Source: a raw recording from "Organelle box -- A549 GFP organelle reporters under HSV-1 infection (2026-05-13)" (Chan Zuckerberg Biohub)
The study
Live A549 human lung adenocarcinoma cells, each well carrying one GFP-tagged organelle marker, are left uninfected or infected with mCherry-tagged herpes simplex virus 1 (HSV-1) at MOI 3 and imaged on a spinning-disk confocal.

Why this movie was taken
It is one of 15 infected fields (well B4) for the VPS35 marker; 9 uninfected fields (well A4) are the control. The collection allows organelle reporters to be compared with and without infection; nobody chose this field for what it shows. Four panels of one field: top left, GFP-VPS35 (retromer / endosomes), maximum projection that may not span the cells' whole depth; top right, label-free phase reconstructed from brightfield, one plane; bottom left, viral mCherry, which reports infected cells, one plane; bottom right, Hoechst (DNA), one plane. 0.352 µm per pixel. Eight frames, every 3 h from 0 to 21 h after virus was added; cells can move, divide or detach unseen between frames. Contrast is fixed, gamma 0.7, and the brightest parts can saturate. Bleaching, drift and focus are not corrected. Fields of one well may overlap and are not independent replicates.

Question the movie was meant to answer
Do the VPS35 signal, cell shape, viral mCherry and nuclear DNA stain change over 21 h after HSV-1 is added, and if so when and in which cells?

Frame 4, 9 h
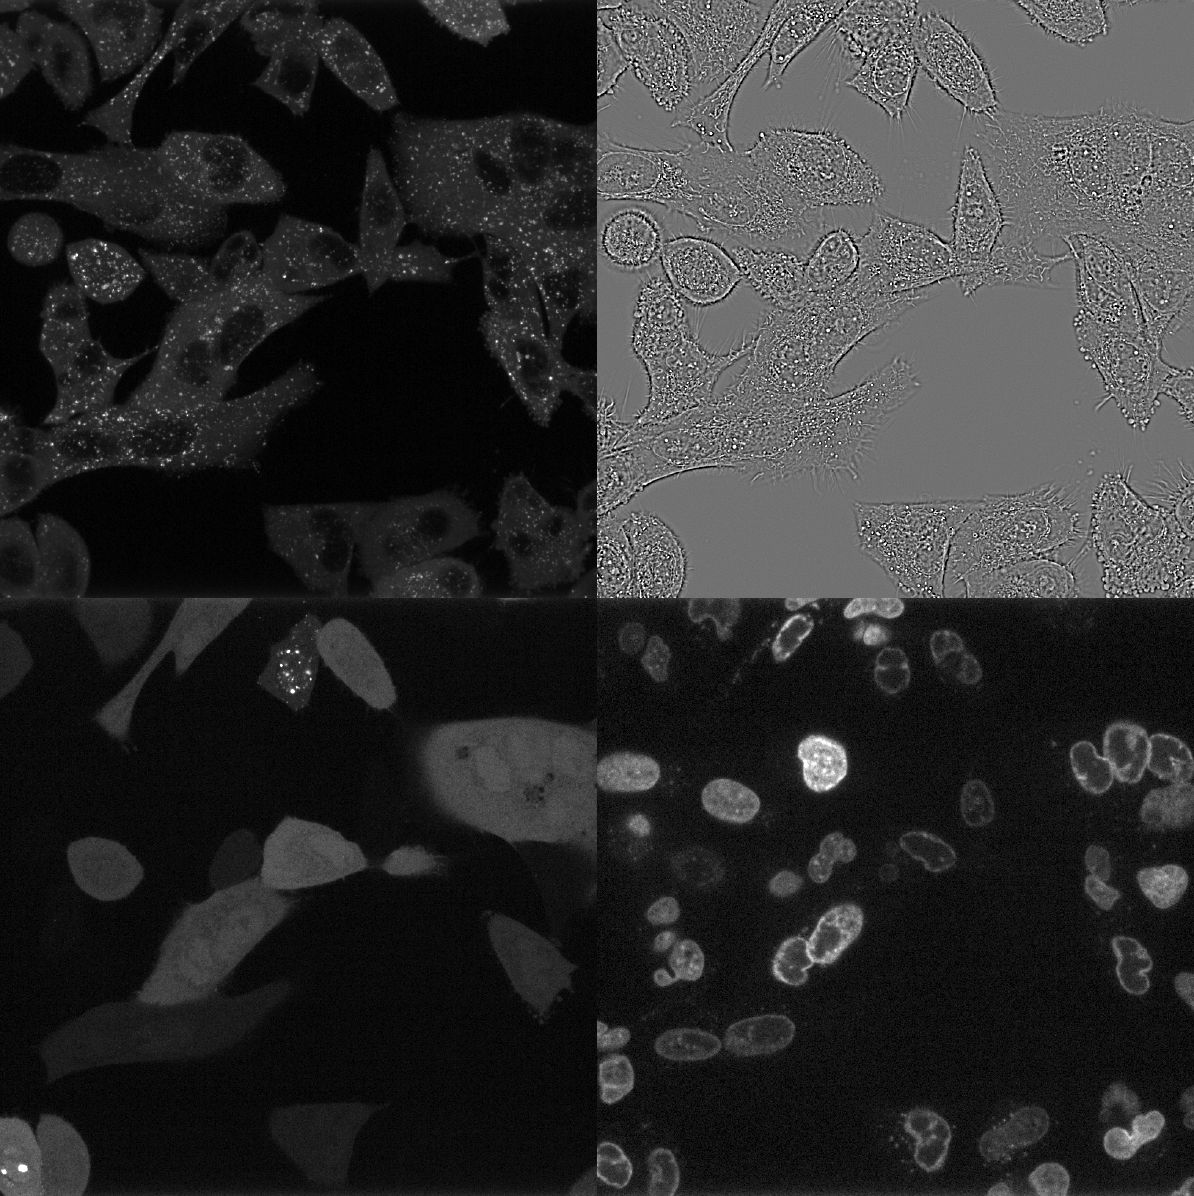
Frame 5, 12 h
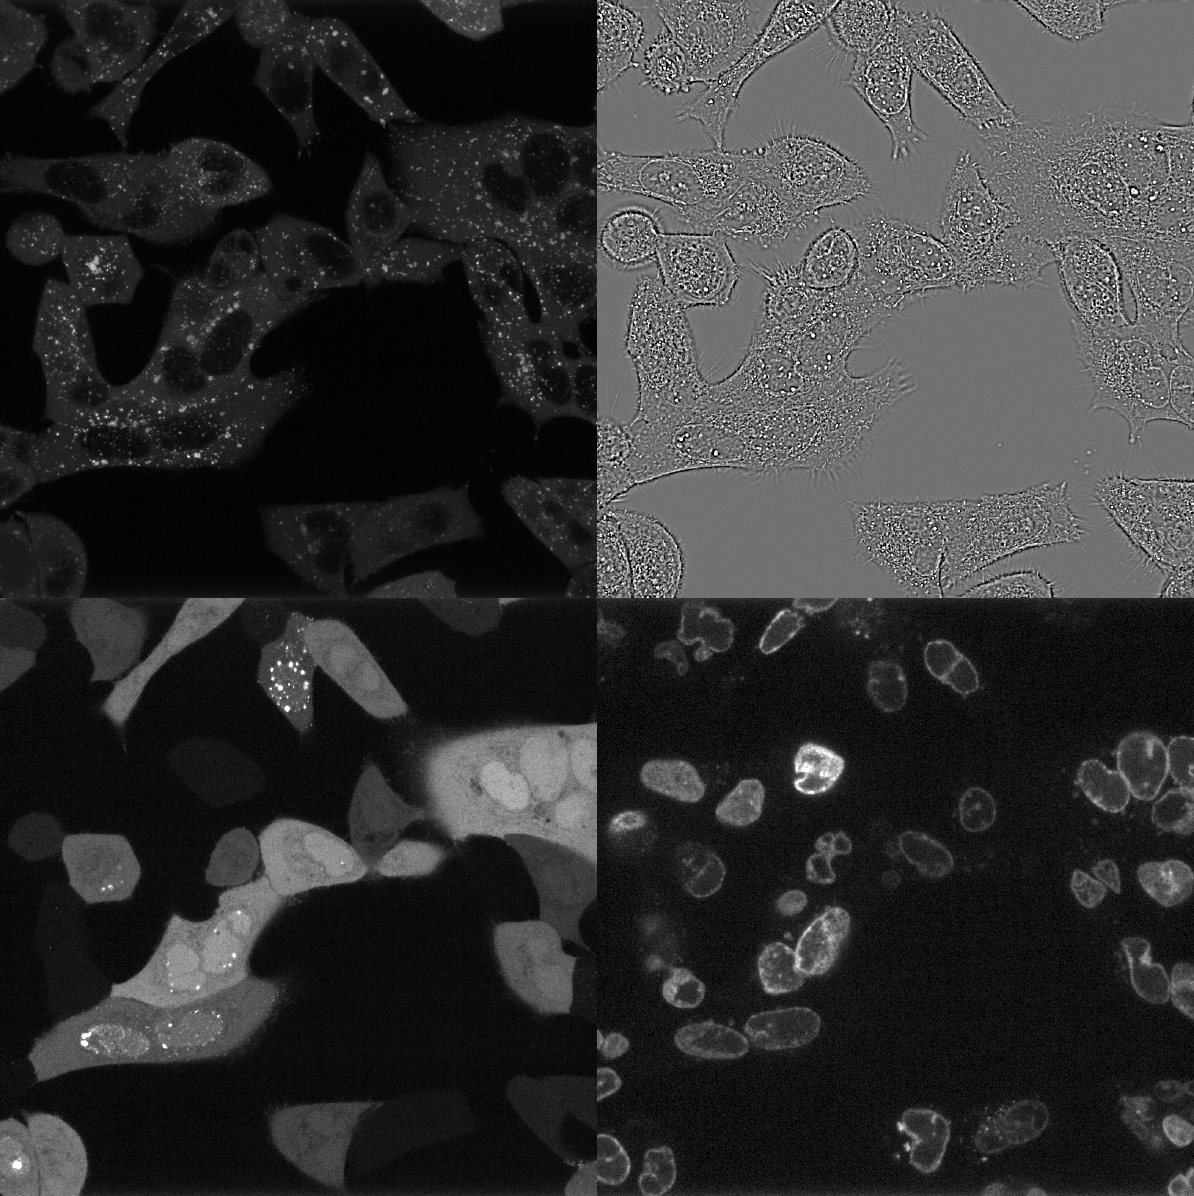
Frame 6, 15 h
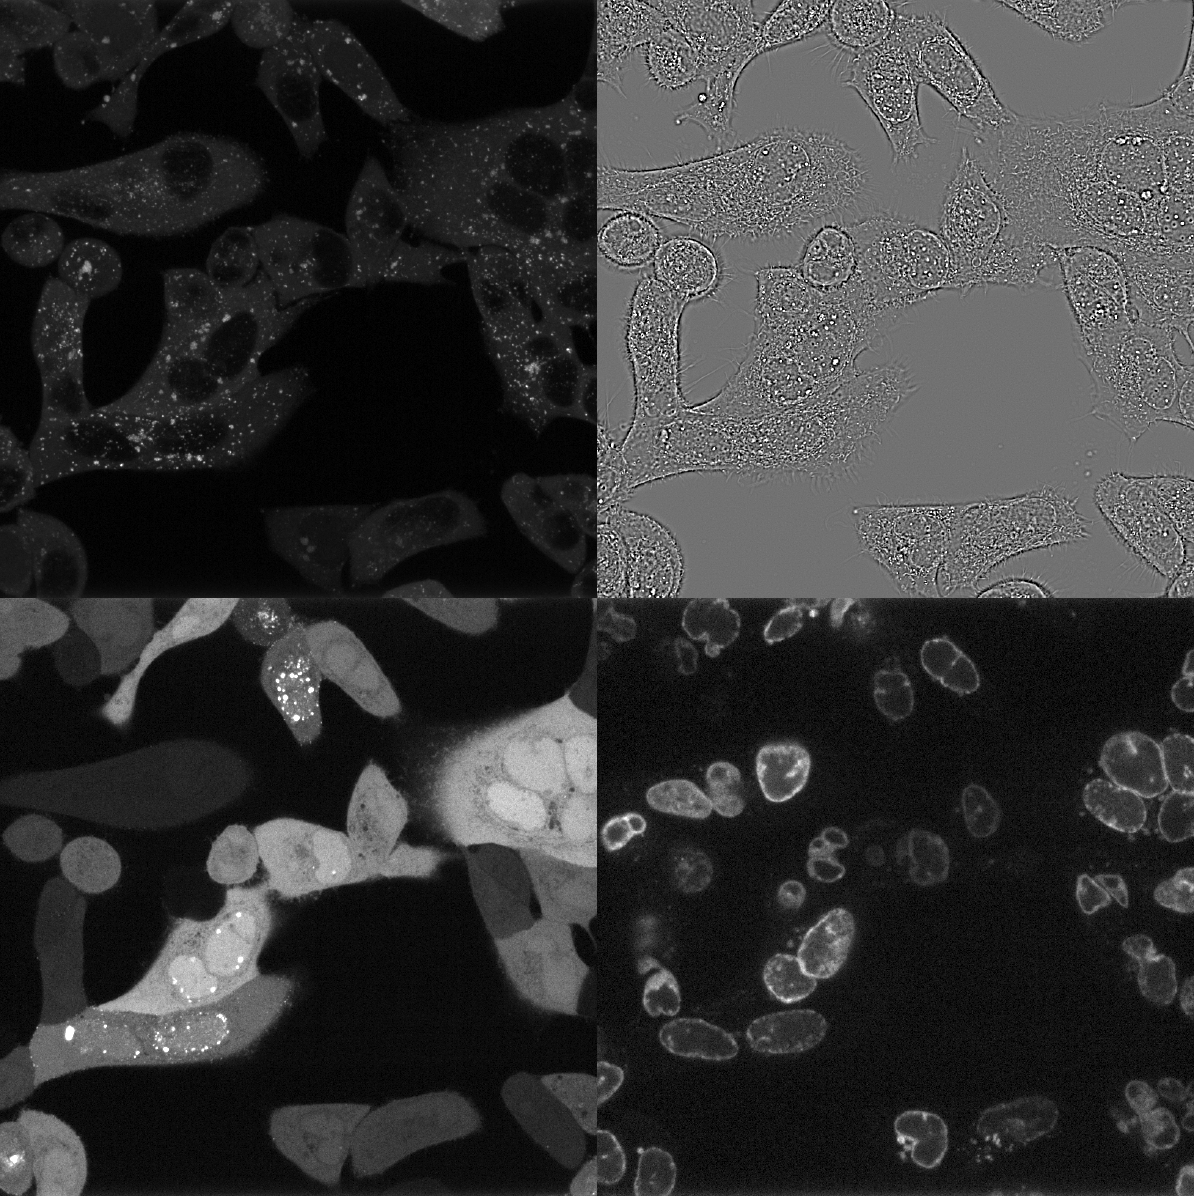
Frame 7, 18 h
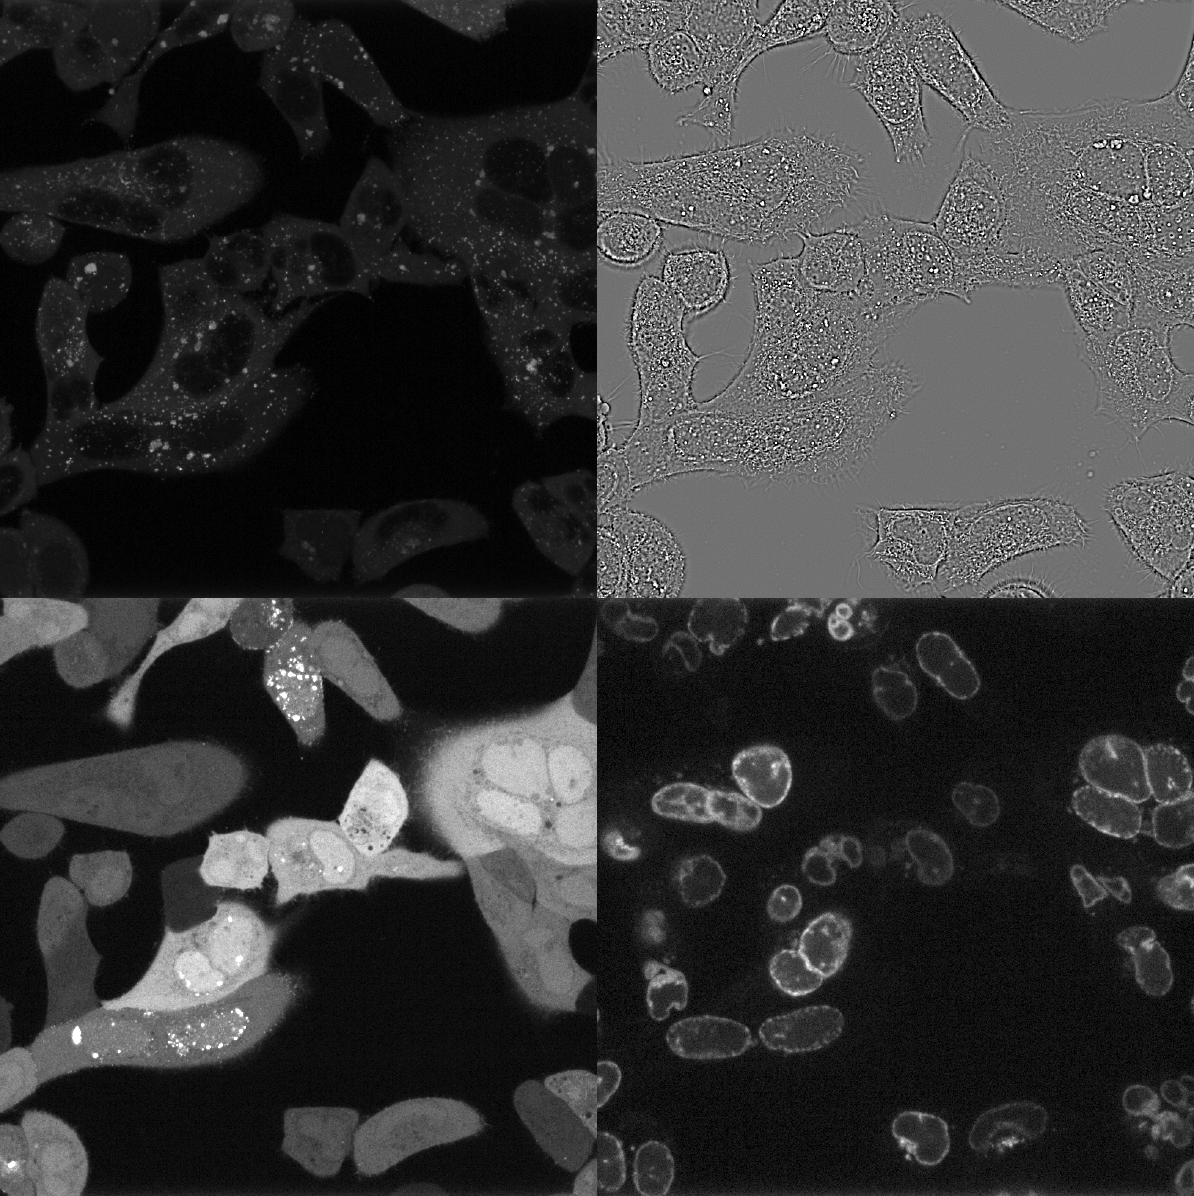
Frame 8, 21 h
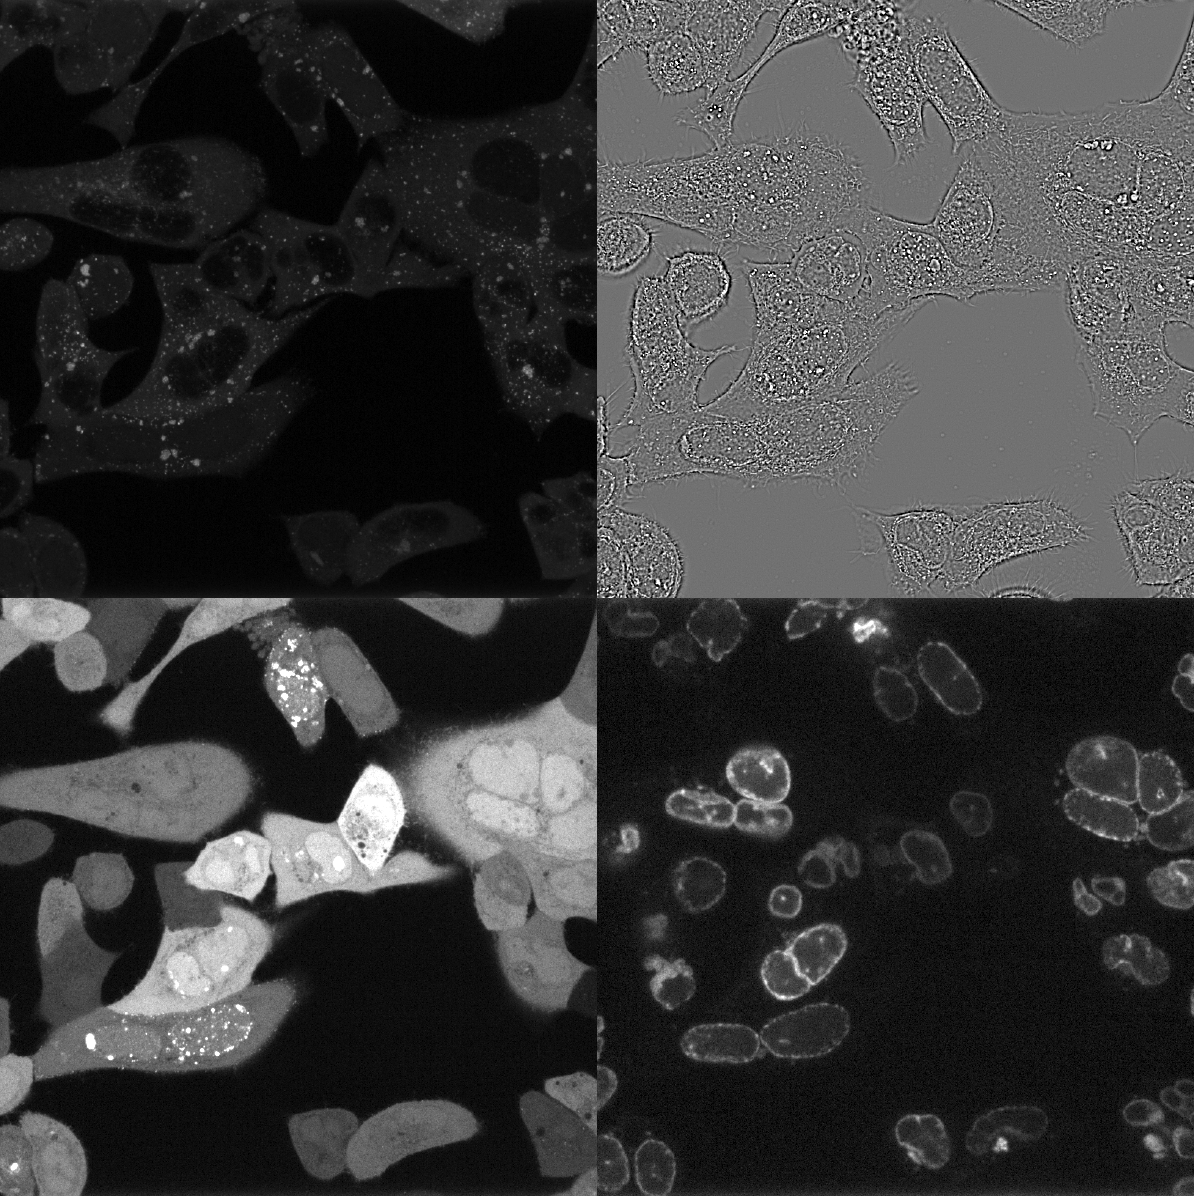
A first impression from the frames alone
Two nuclei in one apparently shared cytoplasm develop different viral mCherry foci. Seen: mCherry is near-even across the body's cytoplasm, yet its nuclei diverge. At 12 h both carry foci. By 15-21 h one nucleus has mainly a single large, very bright mass at its outer end and an otherwise quiet interior, while the other gains many small separate foci along and around its margin. Inference: if the cytoplasm is truly shared, both nuclei draw on the same pool of viral protein. Focus fate would then be set inside each nucleus, for example by number of incoming genomes, time since its replication began, or chromatin. One nucleus may coalesce its material while the other keeps nucleating new sites. This makes the fused body a natural internal control separating nuclear from cytoplasmic causes.

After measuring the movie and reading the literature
Fused cells' nuclei package viral protein differently
In one pair of herpes-infected cells that merged, one nucleus held most of its bright viral label in a single large lump while its neighbour went from 9 to 27 small dots, although the label looked even in their common cytoplasm; only this 1 of 5 shared cell bodies measured showed such a clear lump-versus-dots contrast.

The tests that would settle this cannot be run here: photobleaching across the body, z-stacks, and staining of viral genomes or capsids. What follows is one well-resolved case plus a small count.

HSV-1 fuses cells, bringing nuclei of different cells into one cytoplasm. In the lower body, two cells are separate at 6 h, with near-background GFP between them and no mCherry in either. At 9 h the gap has closed and mCherry is even along one body, without foci. GFP is a maximum projection, which could hide a gap but hardly create one; closure is backed by the single-plane mCherry.

Foci are first seen at 12 h. Both nuclei have nine, but the left already has 76% of its focus signal in one focus and the right 35%. Left counts then stay at 6-9, with one mass of 12-14 square µm replacing two blobs; right counts rise to 27, the largest holding 14%. Shifting the regions does not change this, and the measurement finds none at 0-9 h or in an uninfected field. Amount differs too: focus signal is higher on the left at 12 h and on the right by 21 h (35k vs 62k). So the nuclei differ in both amount and packaging.

How general is it? Of 5 apparently shared bodies with a clearly focus-bearing nucleus, in three fields of one well, 1 shows the clear lump-versus-many contrast, 2 have foci concentrated in one nucleus, and 2 have similar signal. Bodies were chosen by eye. A field_B_4_9 pair that looked unlike at 9 h was balanced by 18 h, which speaks against lasting nuclear identity. Among 15 focus-positive regions, 28% of random pairs differ as much as these nuclei at 18 h. The simplest reading is that usual variation between cells can remain between nuclei after fusion. The body is not a clean internal control: its nuclei came from two cells, whose genome number, timing and chromatin may have differed.

Could processing produce it? The mCherry panel is one reduced, gamma-scaled slice. Reduction could merge close foci, saturation hides structure in the mass, and foci above or below are lost. Rim sharpness is similar and the pattern lasts four frames, so sampling is unlikely but not excluded.

The mCherry construct is unnamed. The nearest paper opened, PMC3432071, reports nuclear aggregates of tagged VP26; PMC5161387 links gene expression to genome number per cell. What is left as new is the comparison of nuclei within a fused cell. Cause is untested.

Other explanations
1. Random nucleation and coarsening without any lasting nuclear difference (about 20%): one pair cannot separate this from genome number or timing.
2. Single-plane sampling (about 15%): mCherry is one slice. Against: Hoechst rim sharpness is similar, left/right 0.28/0.27, 0.36/0.29, 0.36/0.33, 0.35/0.34 at 12-21 h, and the pattern lasts four frames. For: at 15 h the right nucleus is less sharp, and out-of-plane foci cannot be seen. Decisive test (z-stack) not available.
3. Two touching, unfused cells (about 5%): the GFP gap closes and mCherry is even at 9 h without a boundary, while the boundary with the brighter upper body stays sharp. Continuity itself is untested.
4. Tag-driven aggregation: would explain what the foci are but not alone why the nuclei differ. Construct unknown, so compatible with any of the above.
5. Saturation: the left mass saturates (61-129 px), so its share is a lower estimate, but left/right totals may be distorted.

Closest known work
Nearest, PMC3432071 (passages opened): tagged HSV-1 capsid protein VP26 aggregates in nuclei, depending on tag, cell type and stage; cells are scored by pattern. Same: bright nuclear foci of viral fluorescent protein. Left as new: comparison of two nuclei in one fused cell, not seen in the passages read.
PMC5161387 (passages opened): limited numbers of genomes start infection in each cell and correlate with expression; its introduction cites compartments that start from single genomes and coalesce. Same: a candidate cause. Differs: per cell, not nuclei in shared cytoplasm.
PMC7948757 (passages opened): staged HSV-1 reporters, including VP26-eYFP, live. Differs: no comparison of nuclei in fused cells seen.
PMC5138200, PMC8673650, PMC5378911, PMC5671993 (not opened, abstracts only): genome number, capsid movement near chromatin, egress channels, timing variation.
PMC3269065, PMC3102408: not in the open collection; known only as references in PMC5161387.

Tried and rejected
- My first statement that only packaging differed, not amount, was withdrawn: focus totals differ and reverse.
- Automatic nuclear masks failed at 15 h (left) and 21 h; replaced by hand ellipses, with jitter tests.
- Upper-body ellipses at 21 h and several field_B_4_9 ellipses were misplaced; replaced at 18 h.
- field_B_4_13 middle pair (14 vs 0 foci, cytoplasm 124 vs 108 at 18 h) not counted: separate at 9-12 h and a boundary may remain afterwards.
- Main bottom-left neighbours (1 vs 0 foci) not counted: at the frame edge, shared cytoplasm not shown.
- field_B_4_2 bright pair (4 vs 0) not counted: no true foci in the picture.
- Bodies without a clear focus-bearing nucleus (main right, field_B_4_13 top and left) not counted.
- 'Binucleate before infection' rejected for the main body: two cells at 6 h.
- One search was refused when the allowance ended.

